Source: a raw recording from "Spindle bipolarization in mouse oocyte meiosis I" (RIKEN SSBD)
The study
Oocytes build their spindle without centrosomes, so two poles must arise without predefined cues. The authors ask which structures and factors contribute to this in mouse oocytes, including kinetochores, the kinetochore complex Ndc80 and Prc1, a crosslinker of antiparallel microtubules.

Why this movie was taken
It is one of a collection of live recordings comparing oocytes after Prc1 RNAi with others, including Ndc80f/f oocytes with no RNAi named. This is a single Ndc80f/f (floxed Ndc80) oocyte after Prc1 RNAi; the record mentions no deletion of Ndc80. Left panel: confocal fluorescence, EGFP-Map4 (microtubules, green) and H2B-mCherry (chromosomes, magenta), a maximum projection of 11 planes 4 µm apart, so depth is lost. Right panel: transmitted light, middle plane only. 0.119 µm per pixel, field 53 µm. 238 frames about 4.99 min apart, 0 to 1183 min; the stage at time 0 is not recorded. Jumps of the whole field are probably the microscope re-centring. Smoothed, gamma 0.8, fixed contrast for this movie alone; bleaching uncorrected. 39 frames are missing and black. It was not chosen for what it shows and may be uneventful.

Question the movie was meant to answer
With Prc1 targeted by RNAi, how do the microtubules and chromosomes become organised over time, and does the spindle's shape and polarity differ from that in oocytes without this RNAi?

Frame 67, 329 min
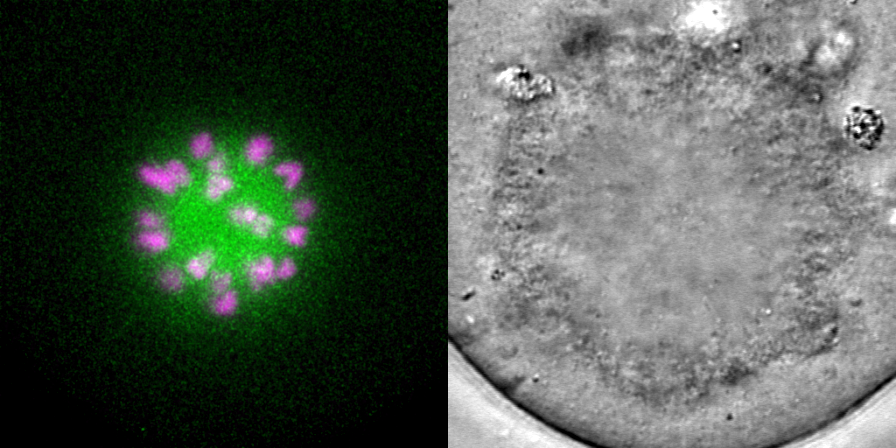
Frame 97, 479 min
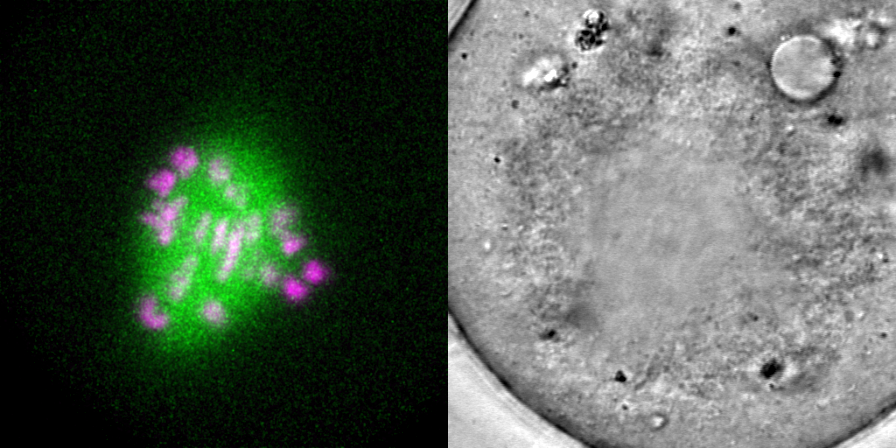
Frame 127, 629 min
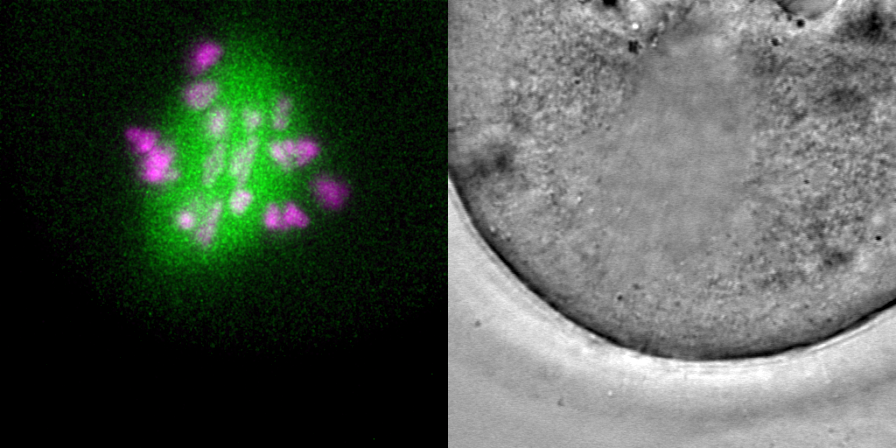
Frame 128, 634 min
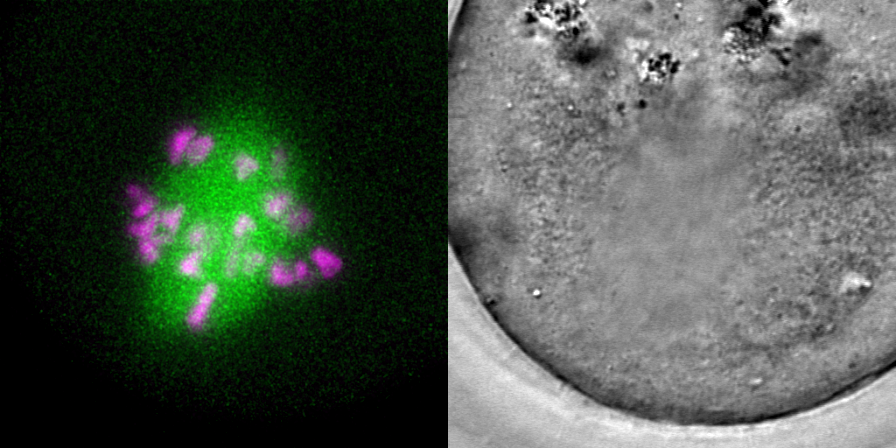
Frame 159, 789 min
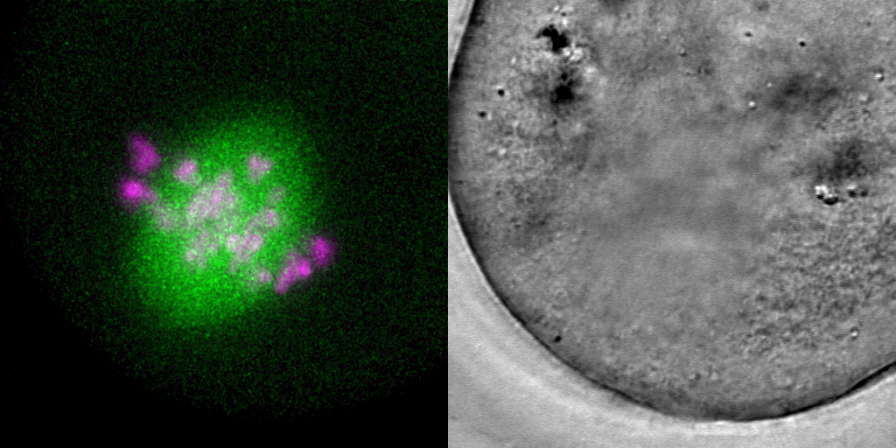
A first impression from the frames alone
Some bivalents look stretched along the axis while lying well off the equator. At 574 min a rod-shaped bivalent about 6 µm long lies along the axis in one half-spindle, apart from the band. At 604 min an axial rod trails beyond the opposite side of the band, and at 634 min a rod of about 5 µm lies near that end. The notes explain poor alignment mainly by missing or unstable two-sided attachment. A stretched but off-centre bivalent suggests something else: it may be pulled from both sides, with forces that no longer depend on position and so do not centre it. In mitotic human cells, Prc1-crosslinked bridging overlaps have been reported to help centre chromosomes through overlap-length-dependent force. Loss of centring without loss of tension would be a specific prediction of Prc1 depletion. That these rods are under tension is inferred from shape.

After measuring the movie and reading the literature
Some stretched chromosomes stray from the spindle's middle
In one mouse egg cell treated to deplete Prc1, five times a rod-shaped, apparently stretched chromosome pair was followed away from the spindle's middle: three times a shorter body was next seen nearer a spindle end and twice the rod went back to the middle, but whether it was under tension, and whether Prc1 loss caused it, could not be tested.

A bivalent pulled towards both poles becomes a rod along the spindle and normally sits at the equator. The first reader saw rods far from the equator after Prc1 RNAi and proposed that tension persisted while centring was lost. The deciding tests, kinetochore distance, end-on fibres and more RNAi oocytes, cannot be run on this movie.

Rods are there. The clearest, at frame 128, is isolated, narrow, 5.3 µm long and 9.3 µm from the spindle centre. The most striking, at 116-118, is wider and two-stranded; it may be two bivalents. I first used its signal as proof, but the narrow rods carry as much, so this stays open. The rod at 122 may be overlapped.

Five episodes were followed by eye. In three, a shorter body was next seen nearer a pole: one cleanly (128 to 129, 5.4 to 4.0 µm, signal 130 to 121), two with uncertain identity. In two, the rod rejoined the band (frames 164-169 and 213-223). Centring therefore still worked at least twice. Yet rods stayed elongated off centre for 10-15 min in some episodes, and one was elongated again at 220-222 before returning. That partly favours the first reader, and I do not exclude retained tension.

Off-centre detections were commoner than in the single control (22 of 46 versus 2 of 17 at 4 µm or more). Detections repeat chromosomes, some main hits look merged, and overall off-equator object length was alike in both movies. The control aligned sooner in a longer spindle, so time spent unaligned could explain the difference. Dependence on Prc1 is untested.

Projection could contribute: 11 planes 4 µm apart are collapsed, neighbours can join into one rod, tilt can shorten one, and identity is lost at 5-min gaps and black frames. It explains the narrow rod at 128 less readily.

The source reports delayed bipolarity, more misalignment and checkpoint-dependent delay, and calls meiosis I attachments inherently unstable. In human cells displaced pairs after PRC1 removal have lower inter-kinetochore distance, the reverse of the reader's prediction, although that is mitosis. Partial Kif11 loss in mouse oocytes also mixes stretched and unstretched bivalents.

Transient, unstable two-sided attachment is the best reading, at about 55%. Left as new is a description of a few excursions in one oocyte. Kinetochore tracking in 3D at 1-min intervals, with control and RNAi oocytes matched for spindle shape, would test it: loss of stretch before poleward movement favours detachment, sustained stretch at constant offset favours lost centring.

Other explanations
1. Centring lost with tension kept through missing Prc1 bridging overlaps (the first reader; about 12%). For: rods stay elongated 5-9 µm off centre for 10-15 min in some episodes, and off-centre detections are more frequent than in one control (22 of 46 versus 2 of 17). Against: 2 of 5 followed rods came back; 3 of 5 were followed by a shorter poleward body; in human cells displaced pairs after PRC1 removal had lower inter-kinetochore distance. Not excluded.

2. Overlap or projection (about 15% for the whole finding). For: (a) is wide and two-stranded, (b) may be overlapped, tilt can mimic shortening. Against: the rod at 128 is isolated and narrow. Its signal fell only 7%, but that is a weak test in a maximum projection.

3. Elongation without two-sided pulling (about 13%): arms drawn out by lateral microtubules or polar ejection force on a one-sided attachment. For: nothing here marks kinetochores. Against: the measured rods at 116, 117, 122 and 128 lie within 3-16 degrees of the axis and shorter bodies are seen when further poleward.

4. Stage and exposure (about 5% as the sole cause, but not excluded as a contributor): the control aligns sooner in a longer spindle (aspect 1.7-1.9 at frames 65-105, against 1.2-1.5 in main), so it spends less time with unaligned bivalents. This could explain the difference from control under any reading.

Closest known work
Nearest, opened: PMC7253481 (source). Same oocytes, misalignment after Prc1 RNAi; no per-bivalent stretch in the passages read. Left as new: only the description of a few stretched bivalents off centre and their fates, in one oocyte.

PMC7924949 (opened in passages): acute PRC1 removal in human mitotic cells moves kinetochores off the equator; displaced pairs have lower inter-kinetochore distance; mitosis with centrosomes.

PMC12457643 (opened in passages): Kif11-haploinsufficient mouse oocytes; stretched bivalents in the inner and unstretched in the outer equator; position across the equator, not along the axis.

PMC12214816 (opened in passages): MPS1, NDC80 and PRC1 in bipolarization, gradual attachment stabilization; nothing found on off-centre stretched bivalents.

PMC3816256 (opened in passages): Sgol2 loss in mouse oocytes delays bi-orientation and increases stretching with less end-on attachment; different gene.

PMC9364240 (abstract only): flux-driven centring in human spindles. PMC7363986 (abstract only): unstable attachments in meiosis I. Kitajima 2011, Yoshida 2015, Gui and Homer 2012 and Lane 2012, cited in the source, were not opened and could already describe such movements in normal oocytes.

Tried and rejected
Off-equator objects of any shape: median length similar in main and control (3.41 and 3.32 µm); this counts against a general lengthening.

Stricter rod filter (length at least 4.5 µm, half-position at least 0.35): main 21 detections in 120 frames; control 2 in 10 frames (48-60), 0 in 48 (61-120), 1 in 39 (120-170). The control hits at 57 and 59 come when its spindle was nearly round (aspect 1.13 at frame 55), so the axis is unreliable; they were not removed from the counts.

Signal as proof that the 116-118 rod is two bivalents: used in my first version and withdrawn, because narrow rods carry as much.

"Off-centre stretch lasts under 5-10 min": also withdrawn, since 116-118 and 164-167 last 10-15 min.

Not run: automated fate tracking of all detections, blind scoring, matching control and main by spindle aspect. Not possible: counting 20 bivalents in the projection, kinetochore distances, a second RNAi oocyte. Ten searches returned no report of this exact state; that is weak evidence of absence.

